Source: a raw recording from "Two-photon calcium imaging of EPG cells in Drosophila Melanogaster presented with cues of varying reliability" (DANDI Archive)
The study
The authors image EPG head-direction (compass) neurons in walking Drosophila given direction cues of varying reliability, a bright stripe and/or wind, to study how cue reliability shapes the head-direction signal and how cues are combined and learned.

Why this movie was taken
It is one of many recordings, from the block with wind as the only cue, before stripe and wind were paired. Wind is in closed loop: it moves with the fly's own turns. Head-fixed adult female (fly 34, 60D05/GCaMP7f) on an air-supported ball. GCaMP7f brightens with calcium. The protocerebral bridge runs across the frame; each half maps the full circle of directions. Top: fluorescence, mean of 12 planes. Bottom: rise above each pixel's 20th percentile in this clip; leftover brain movement also shows. 183 frames, about 0.33 s apart, 0 to 59.48 s; 3 volumes averaged per frame, rigid motion correction, smoothing, no bleaching correction. Depth is lost; scale not recorded; the view may be rotated or mirrored. The stretch had the most turning of three random ones. Ball heading (cumulative degrees): about 0 until 13.5 s, 190 at 22.5 to 30 s, 364 at 36 s, 904 at 45 to 51 s, 1311 at 58.5 s.

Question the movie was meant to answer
Where along the bridge is EPG calcium activity, and how does it relate over time to the fly's heading when wind is the only cue?

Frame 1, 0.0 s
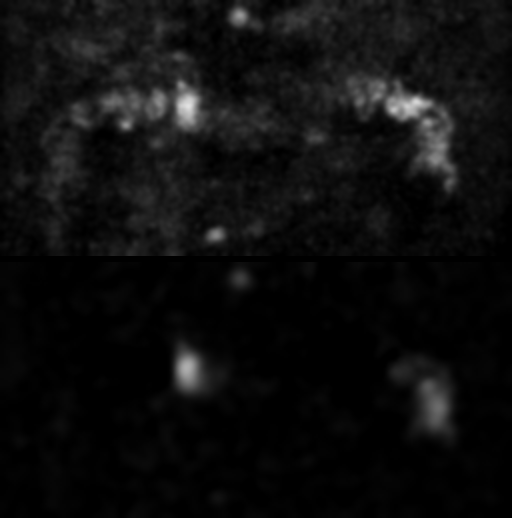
The EPG neurons form the fly's compass. Each has dendrites in one wedge of the ring-shaped ellipsoid body and sends an axon to one glomerulus of the protocerebral bridge, the arched structure filmed here. From other work, local recurrent excitation and broad inhibition, partly through Δ7 neurons in the bridge, keep one bump of activity on the ring. Turning signals from PEN neurons push it around, while ring neurons carrying visual or wind cues anchor it. Because each half of the bridge holds a full map of the circle, one heading should give two bumps, which shift together along the bridge. Here wind alone can anchor the compass, so the test is how well the bumps follow the fly's turns.

The compass now holds what looks like a single heading. GCaMP7f calcium is raised in a compact group of axon terminals near the midline end of one half, and more broadly along the outer, descending arm of the other. Medial in one half and lateral in the other is the pairing expected if both report the same direction. Other glomeruli show only baseline fluorescence, probably because inhibition suppresses them. The ball heading is near 0 degrees and stays there until about 13.5 s, so the bumps should hold still if the compass is stable.

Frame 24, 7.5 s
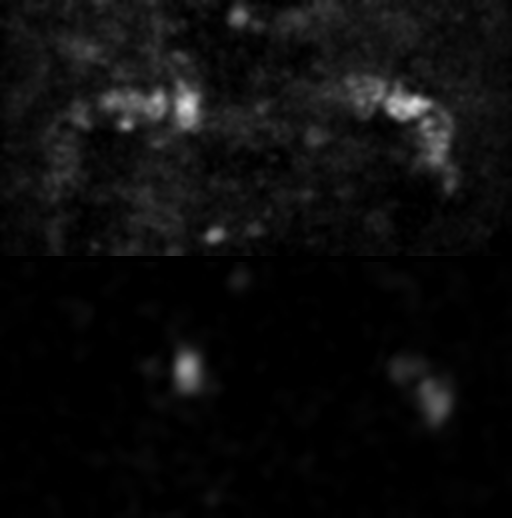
The compass is holding one heading while the fly keeps its own near 0 degrees. Calcium stays raised in the same medial glomerulus of one half and along the same lateral arm of the other, as expected when no net turn drives PEN neurons to push the bump. GCaMP7f decays faster than this 7.5 s hold, so the EPG neurons must still be firing; recurrent excitation probably sustains them. The steadiness does not yet show that wind is anchoring the compass, since the ring can hold a heading without any cue.

Around 4.9 s, activity spread weakly to the more lateral neighbour in the first half and strengthened in the more medial glomeruli of the other, then largely reverted by 6.2 s. Both halves leaned the same way along the bridge, so this may be a small wobble of one shared bump, but it is too brief and slight to count as a heading change. The outermost part of the lateral bump ends somewhat weaker than at the start.

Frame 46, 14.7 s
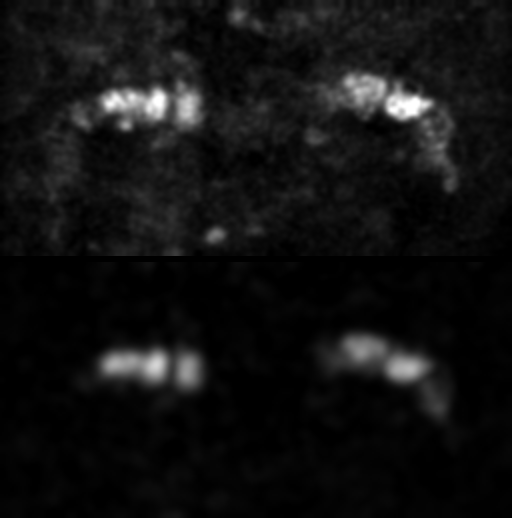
The compass has left its resting heading and started to move as the fly begins to turn. Until 13.4 s the EPG neurons held the same pair of active sites, with calcium in the lateral arm fading slightly. By 14.7 s, activity has spread from the medial glomerulus into its lateral neighbours in one half, and from the descending arm into more medial glomeruli in the other. Both halves shift the same way along the bridge, as expected of one bump pushed around the ring, probably by PEN turning input. The onset matches the ball heading leaving 0 degrees at about 13.5 s.

The activity is also stronger and wider. In other recordings EPG activity rises when flies move, so walking may be boosting it. Calcium persists at the old sites, especially the medial glomerulus, so some of the width may be slow GCaMP7f decay and frame averaging behind a moving bump. Turning signals alone could explain this shift; it does not show wind anchoring.

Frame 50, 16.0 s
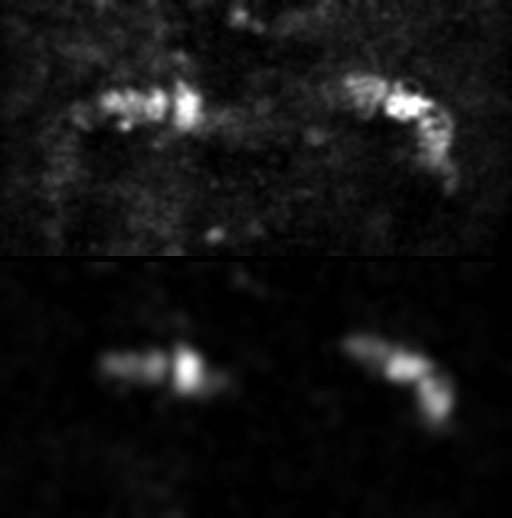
The compass has reversed. Instead of carrying on in the direction it took at 14.7 s, the EPG bump slides back toward its resting site. In one half, calcium climbs in the medial glomerulus while its lateral neighbours fade, and a faint signal appears still closer to the midline. In the other half, the descending arm regains calcium as the more medial glomeruli dim. The exchange is gradual, clearest from about 15.4 s, and matched in both halves, so it is one shared bump moving through adjacent positions rather than a jump.

The rise in the medial glomerulus must be renewed firing, since slow GCaMP7f decay can only lower the signal; the fading neighbours may still carry some decaying calcium. The fly really is turning back: ball heading falls from 7 degrees at 15.0 s to -32 at 16.5 s. PEN input pushing the other way is therefore the simplest cause, and falling heading goes with inward movement along the bridge. Agreement of bump and turn is what self-motion integration alone would give, so it does not show that wind is acting. The earlier shift now looks like an excursion, not the start of steady one-way rotation.

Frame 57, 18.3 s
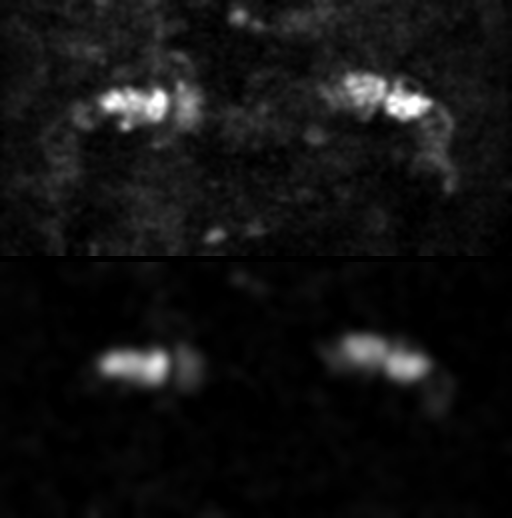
The EPG compass has left its resting heading again, in the same direction as at 14.7 s but more completely. The return first finished: by 16.3 s the bump was narrow, confined to the medial glomerulus and a faint site nearer the midline in one half, and centred on the descending arm in the other. It held there until about 16.7 s, then turned back. By 18.3 s the lateral neighbours dominate the first half while the medial glomerulus is weak; in the other half the arm has faded and more medial glomeruli have brightened.

The matched shift again fits one bump passing between adjacent ring positions, probably driven by PEN turning input. The lateral neighbours fell near baseline between 16.0 and 16.3 s, so calcium lag here is short and the bump's width at 14.7 s was probably more firing than leftover calcium. Ball heading bottoms at -32 degrees at 16.5 s, just when the bump sits farthest inward, then climbs to 15 by 18.0 s while the bump moves outward by rather more than one glomerulus. So far the compass follows both senses of turning, at least in direction; self-motion input alone could do this, so wind anchoring remains untested.

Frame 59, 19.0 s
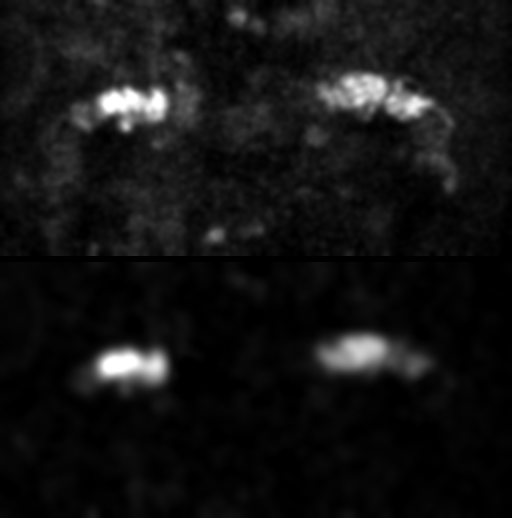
The EPG bump keeps moving the same way and has now fully left its resting heading. In one half, the medial glomerulus that held the bump through the opening rest falls to near baseline by 18.6 s, while calcium climbs in its lateral neighbours, most in the outer part. In the other half, activity drains from the glomeruli beside the descending arm and builds closer to the midline. Rising calcium at the leading side means newly recruited firing. The emptying behind probably reflects Δ7-mediated and other inhibition silencing those EPG neurons, with some GCaMP7f decay still in the trailing glomeruli.

Most of the shift occurs by 18.6 s; by 19.0 s the leading edges barely advance, so the bump is slowing. Ball heading rises from 15 degrees at 18.0 s to 46 at 19.5 s, in the same sense as the turn that began this shift, so PEN drive again fits the direction. The bump covers about 60 degrees of the map over that 31-degree turn, so its step is larger than the turn. A pause within the turn could explain the slowing, but heading sampled every 1.5 s cannot show one. Wind's contribution stays unresolved.

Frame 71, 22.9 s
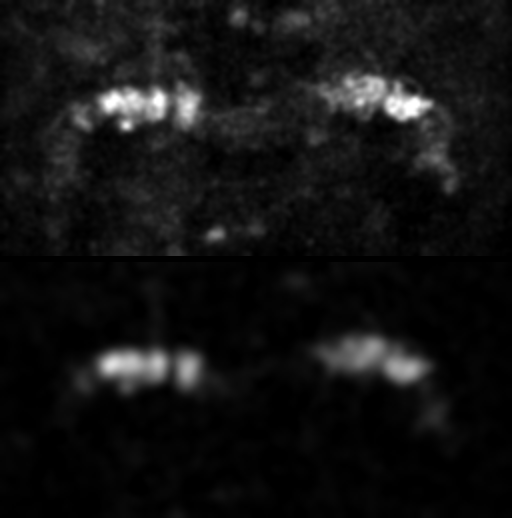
The EPG compass stops following the fly. It holds its outward heading for about two and a half seconds and then begins sliding back toward the resting site, although the fly keeps turning in the sense that first drove the bump outward. Ball heading climbs from 46 degrees at 19.5 s to 81 at 21.0 s and 190 at 22.5 s. Until 21.6 s, calcium nevertheless stays in the lateral neighbours of one half and the more medial glomeruli of the other, apart from a brief inward wobble with dimming near 20.3 s. From 22.2 s the old medial glomerulus fires again, and in the other half calcium climbs beside and then faintly down the descending arm. The original sites dim by 22.9 s but stay active, making the bump broader and lower, as if caught mid-shift; frame averaging may add some width.

The turn should have carried the bump some three glomeruli farther outward, so the compass has lost its earlier match with heading. Turning signals too weak to move the bump, uneven ring connections that hold it in a favoured place, or wind pulling it elsewhere could each do this; the movie reports none of them directly.

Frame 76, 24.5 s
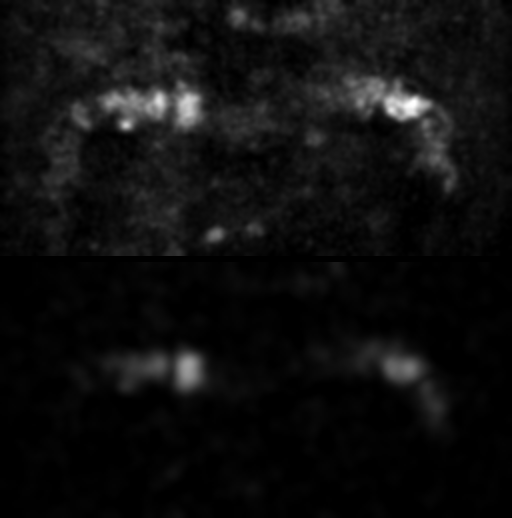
The EPG compass settles close to its original resting site, with a narrower, weaker bump, although the fly is no longer turning. The change is mostly loss on the trailing side. In one half the lateral neighbours dim sharply by 23.2 s as the medial glomerulus peaks, then linger until about 24.2 s before fading again. In the other half the more medial glomeruli fade, leaving activity beside the descending arm and weakly along it. After 23.2 s the medial glomerulus gains no further calcium, so the peak shifts mainly because its competitors fall silent, probably through inhibition plus GCaMP7f decay.

The overall drop probably reflects the fly standing still, since EPG activity falls at rest in other recordings. Ball heading stays at 190 degrees, so a bump still following a turn now looks unlikely. The compass holds nearly its 0-degree position half a turn away, which suggests its offset slipped, though wind pulling it here is not excluded.

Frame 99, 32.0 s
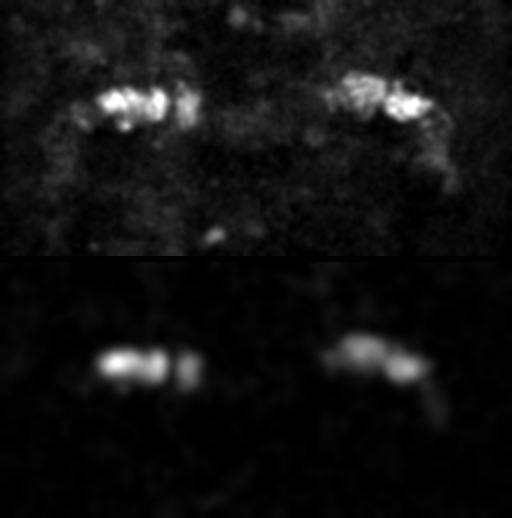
The EPG compass first completes its return to the original site and holds it while the fly stays at 190 degrees, then surges away as the fly starts turning again. By about 27 s the lateral neighbours in one half and the glomeruli beside the descending arm in the other have nearly emptied, leaving a weak, narrow bump in the medial glomerulus and on the arm. It lasts until about 30.7 s, too long for leftover calcium, so recurrent excitation probably sustains it. This is the 0-degree pairing. Closed-loop wind should now come from about the opposite side, so wind pulling the bump here looks less likely and a slipped offset more likely.

By 32.0 s the lateral neighbours fire strongly and the other half's activity shifts toward the midline, as at 14.7 s. The timing suits the turn from 190 toward 364 degrees, with PEN drive pushing the bump and walking probably boosting it. The medial glomerulus stays active, so the bump is broad.

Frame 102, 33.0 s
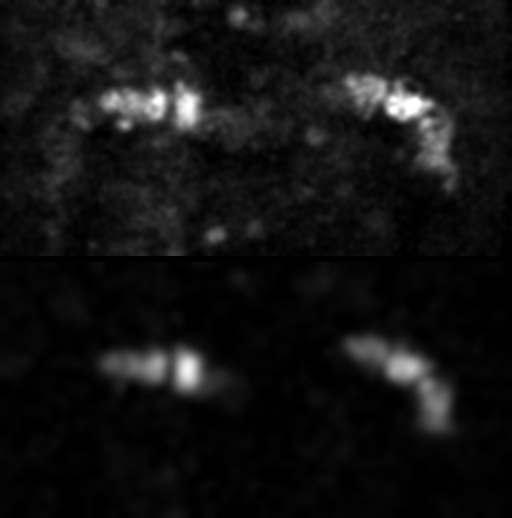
The EPG compass has reversed again: within a second of surging outward, the bump slides back toward its resting site. In one half, calcium in the lateral neighbours falls step by step, the outermost most, while the medial glomerulus climbs to become the peak and a faint signal appears nearer the midline by 33.0 s. In the other half, the more medial glomeruli dim, those beside the descending arm stay strong, and the arm itself refills. The rises at the leading side need new firing, so this is a bump moving through adjacent positions, not just decay of the outward surge.

Unlike the similar reversal at 16.0 s, this one has no counter-turn to explain it in the heading record: the ball goes from 228 degrees at 31.5 s to 249 at 33.0 s, still in the sense that went with outward movement. A brief opposite turn between samples, with PEN input pushing inward, remains possible. Otherwise the bump is slipping back to a favoured site against the net turn, as it seemed to do near 22 s.

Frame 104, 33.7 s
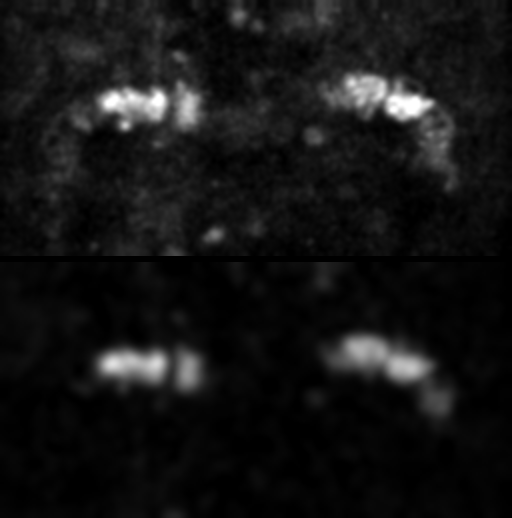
The EPG compass turns back before passing its resting site and swings outward again, mostly within a third of a second. At 33.3 s the inward slide was ending: the medial glomerulus was still strongest, but the faint activity nearer the midline was fading. By 33.7 s the medial glomerulus has lost much of its calcium and its lateral neighbours have flared, most in the outer part. In the other half, the descending arm dims while the more medial glomeruli brighten, with weak new activity still closer to the midline.

These rises need new firing, and the matched shift suggests a brief, strong PEN push; the trailing drop suggests inhibition plus GCaMP7f decay. A fast turn fits: ball heading jumps from 249 degrees at 33.0 s to 363 at 34.5 s, in the sense that has gone with outward movement since 16.5 s. So the compass can still respond to turning in the right direction, even though it slid the wrong way just before. Whether that slide was a brief counter-turn or slippage toward a favoured site cannot be separated at this sampling.

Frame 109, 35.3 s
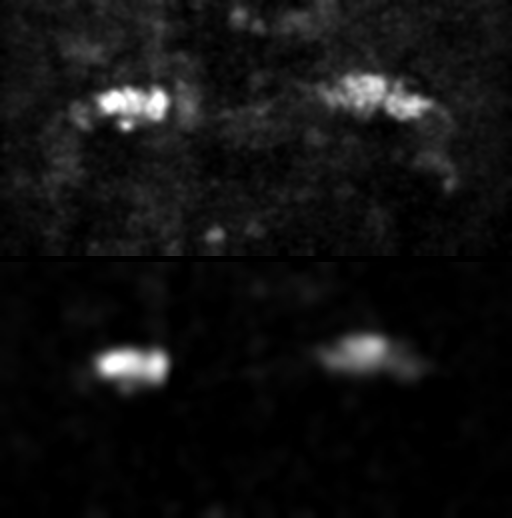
The EPG compass stops advancing and sharpens at the outward position that it held from about 19 to 21.6 s. The early part of the interval still includes some recruitment: calcium rises in the outer part of the lateral neighbours in one half until about 34.3 s, and in the more medial glomeruli of the other until about 34.6 s. After that, the leading edges gain no new glomeruli. The fly has stopped too: ball heading is 363 degrees at 34.5 s and 364 at 36 s, so PEN turning input has probably ceased.

The trailing side empties gradually. The medial glomerulus falls to near baseline by 35.0 s, the descending arm by about 34.6 s, and the glomeruli beside it are weak by 35.3 s. Inhibition probably silences these losing neurons while GCaMP7f decay slows the visible fade.

Unlike after 32.0 s, the bump does not slip straight back, so a pause in turning does not by itself return it to a favoured site. The fly has come round to nearly its starting direction, yet the bump stays more than two glomeruli from where it sat in the opening rest, so its offset from heading has changed.

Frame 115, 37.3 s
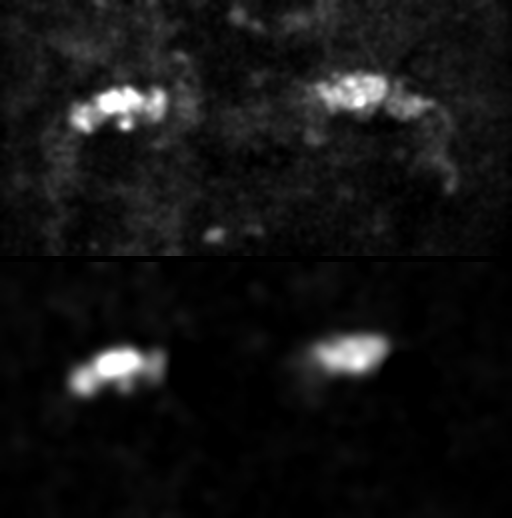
The EPG compass pauses at its outward position until about 35.9 s, then moves on in the same direction, apparently past where the earlier outward shifts stopped. In one half, the next glomerulus toward the descending arm starts to fire at 36.3 s, stalls briefly, then brightens strongly by 37.3 s, while the innermost of the active lateral neighbours fades. In the other half, the glomeruli beside the descending arm drop out by 36.3 s and calcium builds closer to the midline.

The new site was near baseline, so its rise is fresh firing: the bump is translating rather than merely sharpening. PEN input has probably resumed, with inhibition silencing the trailing side. The onset fits the fly leaving 364 degrees at about 36 s on its way to 904 by 45 s, which supports outward as the direction of net turning. The peak has moved only about one glomerulus or less, and turning input alone could explain this, so wind anchoring remains untested.

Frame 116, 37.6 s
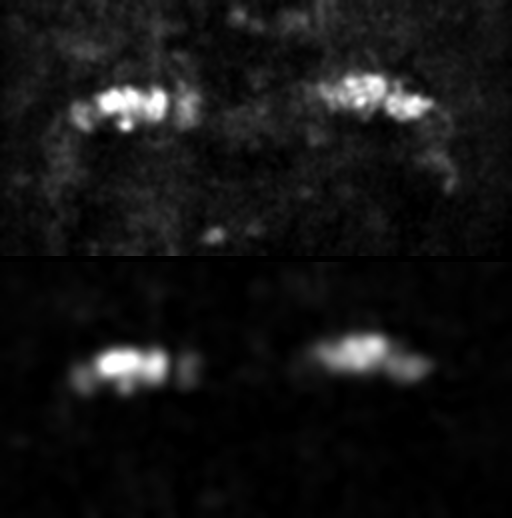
The EPG compass turns back within a third of a second: the bump retreats from the site it had just recruited and leans toward its resting site. In one half, the glomerulus nearest the descending arm loses much of its calcium, while the innermost lateral neighbour brightens again and the old medial glomerulus rises from baseline. In the other half, the glomeruli beside the descending arm refire as activity nearest the midline fades.

The rises need new firing, and the matched shift in both halves marks one bump sliding back rather than simple decay. The peak itself stays among the lateral neighbours, so the bump has shifted by perhaps one glomerulus or less and spread on its returning side. Reversed PEN input from a brief counter-turn could do this, as could slippage toward the favoured site.

Net turning is outward here, with ball heading rising from 364 degrees at 36.0 s to 485 at 37.5 s, so any counter-turn must be too short for the 1.5 s heading samples to show. A retreat against an ongoing turn repeats what the bump did near 22 and 33 s, which favours slippage.

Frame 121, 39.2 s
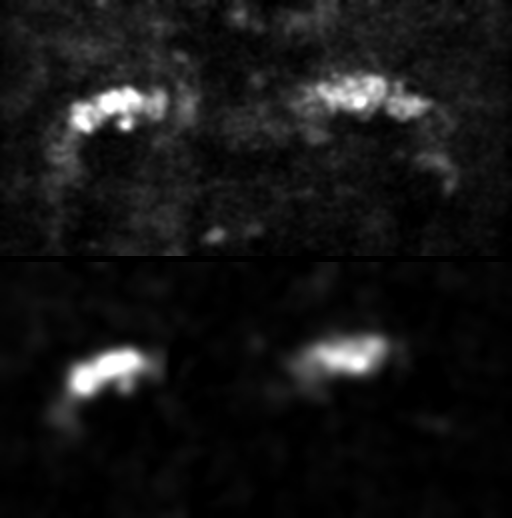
The EPG compass gives up its retreat and moves outward again, farther than at any earlier point I have described. The backward lean lasts until about 38.2 s: in one half the innermost lateral neighbour strengthens while the outermost site dims, and in the other the glomeruli beside the descending arm brighten. The old medial glomerulus fades meanwhile, so the bump narrows instead of returning to rest. From 38.6 s the balance flips. By 39.2 s the outermost site rivals the peak, faint calcium enters the descending arm beyond it, and the other half's activity reaches toward the midline while its arm-side glomeruli fall to near baseline. The arm is faint in absolute terms, but this is close to the strongest signal it has given.

These new rises need fresh firing, probably from renewed PEN drive, with inhibition silencing the trailing neurons. The direction suits the fly, which is spinning fast: ball heading goes from 485 degrees at 37.5 s to 659 at 39.0 s. The amount does not. Since 36.0 s the fly has turned about 295 degrees, enough for more than six glomeruli, while the bump has gained less than two. The compass is badly under-reading this turn, so wind is not holding it to heading.

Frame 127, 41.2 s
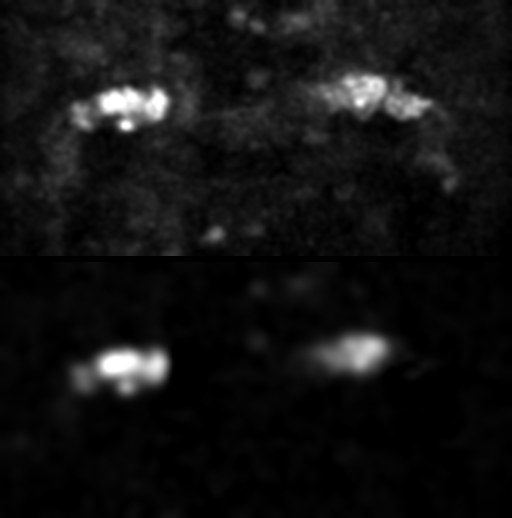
The EPG compass reaches its outward limit at about 39.5 s, then slides slowly back toward rest. In one half, the outermost lateral site peaks and the innermost lateral neighbour falls near silence; from 39.9 s that neighbour refires step by step while the outermost site and the faint signal in the descending arm fade. In the other half, activity nearest the midline withdraws, leaving the bump concentrated toward the descending arm, though the glomeruli beside the arm stay weak.

The climb needs renewed firing, so this is translation of one bump by about one glomerulus or slightly more. It takes over a second, unlike the abrupt flip at 37.6 s. The fly is still turning the other way: ball heading rises from 659 degrees at 39.0 s to 719 at 40.5 s. Steady opposing PEN drive is therefore unlikely, and drift toward a favoured site fits better.

The old medial glomerulus stays silent, so the return is partial. The fly has made almost one whole turn since 36.0 s while the bump has only moved back and forth over a few glomeruli. At these turning rates a real circuit would last several seconds and be plain to see, so the compass is following heading poorly, with little sign of wind anchoring.

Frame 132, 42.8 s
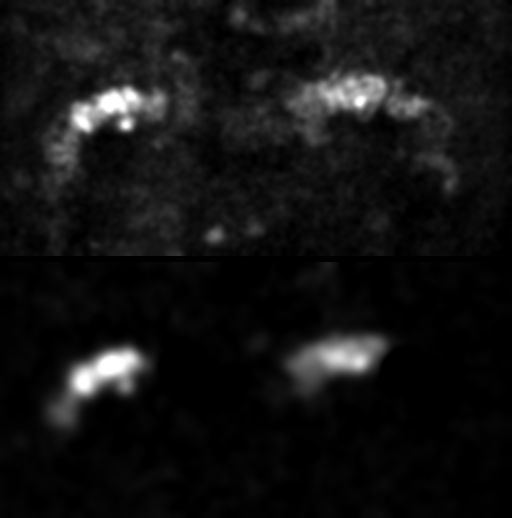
The EPG compass abandons its slow return and swings outward again, back to about the limit it reached near 39.5 s. The turnaround comes at about 41.8 s, when faint calcium reappears in the descending arm of one half. By 42.2 s the outermost lateral site beside it has also brightened, and by 42.8 s it rivals the peak, while the innermost lateral neighbour falls almost to baseline. In the other half, activity spreads toward the midline from 42.2 s and its arm-side edge dims by about a quarter, so there the bump widens as well as moves.

The leading rises need new firing, and the matched direction again suggests PEN drive, with inhibition probably silencing the trailing neurons. This swing goes the way the fly is turning.

With about 45 degrees per glomerulus known from bridge anatomy, the shift is worth only one or two such steps. Ball heading has already gone from 364 degrees at 36.0 s to 790 at 42.0 s, more than one full turn and over nine steps, yet the bump sits about two glomeruli outward of where it was at 36 s. It has not circled the bridge, so the mismatch is real.

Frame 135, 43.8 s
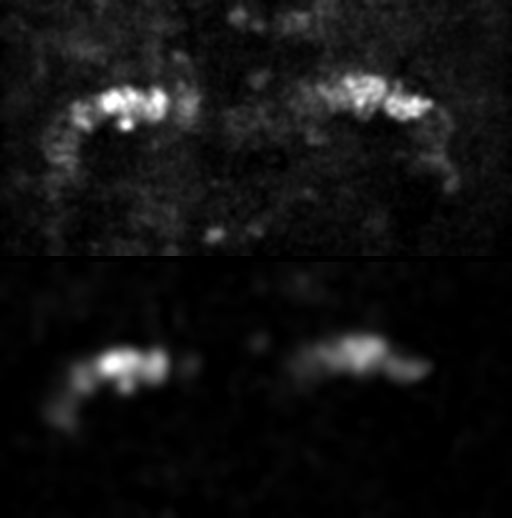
The EPG compass holds its outward limit only until about 43.1 s, then slides back toward rest in both halves. In one half, the innermost lateral neighbour refires from near baseline, clearly by 43.5 s, while the outermost site and the faint descending-arm signal fade; by 43.8 s weak calcium also returns to the old medial glomerulus. In the other half, activity nearest the midline drains, and by 43.8 s the glomeruli beside the descending arm have fired again.

The refiring cannot be GCaMP7f decay, so one bump is translating by roughly one glomerulus, faster than the slow return around 41 s. The slide coincides with the end of the spin: ball heading rises from 790 degrees at 42.0 s to 905 at 43.5 s, then stays there. Loss of the PEN drive that held the bump outward, letting it relax toward the favoured site, fits this better than a counter-turn, which the heading does not show. Since 36.0 s the fly has made one and a half turns with no circuit of the bridge, so heading tracking is poor in this bout.

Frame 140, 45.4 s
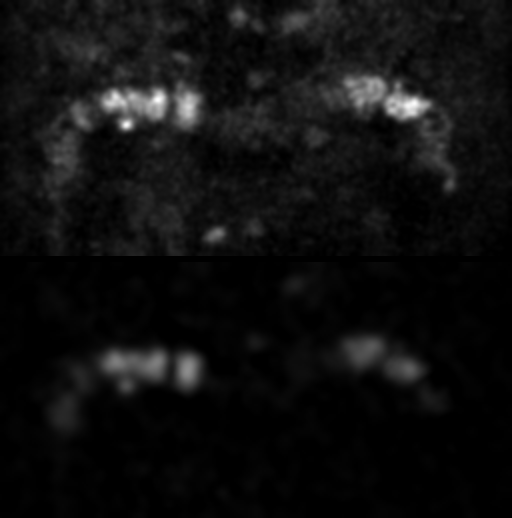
The EPG compass holds its position for about a second, then slides back toward its resting site while the fly stands still. Ball heading is already 905 degrees at 43.5 s and 904 at 45.0 s, so no net turn is driving this. Until 44.8 s the lateral neighbours of one half keep the peak while the returning side briefly falters. From 45.1 s the old medial glomerulus refires from baseline, rivalling the fading neighbours by 45.4 s. In the other half, activity toward the midline drains as the glomeruli beside the descending arm regain calcium, with a faint signal entering the arm. The medial rise is new firing; the overall drop probably reflects the standing still. Weak calcium also lingers in the first half's descending arm, so the bump is less tidy than before.

This resembles the slide from 22.2 s, which also continued once the fly had stopped. Since 904 degrees is about 184 on the circle, the fly again faces nearly its 190-degree direction, so I dismissed wind anchoring too readily: a wind-held compass whose offset was reset by about 24 s could return here. Drift to a favoured site, also occupied at 0 degrees, explains it equally well.

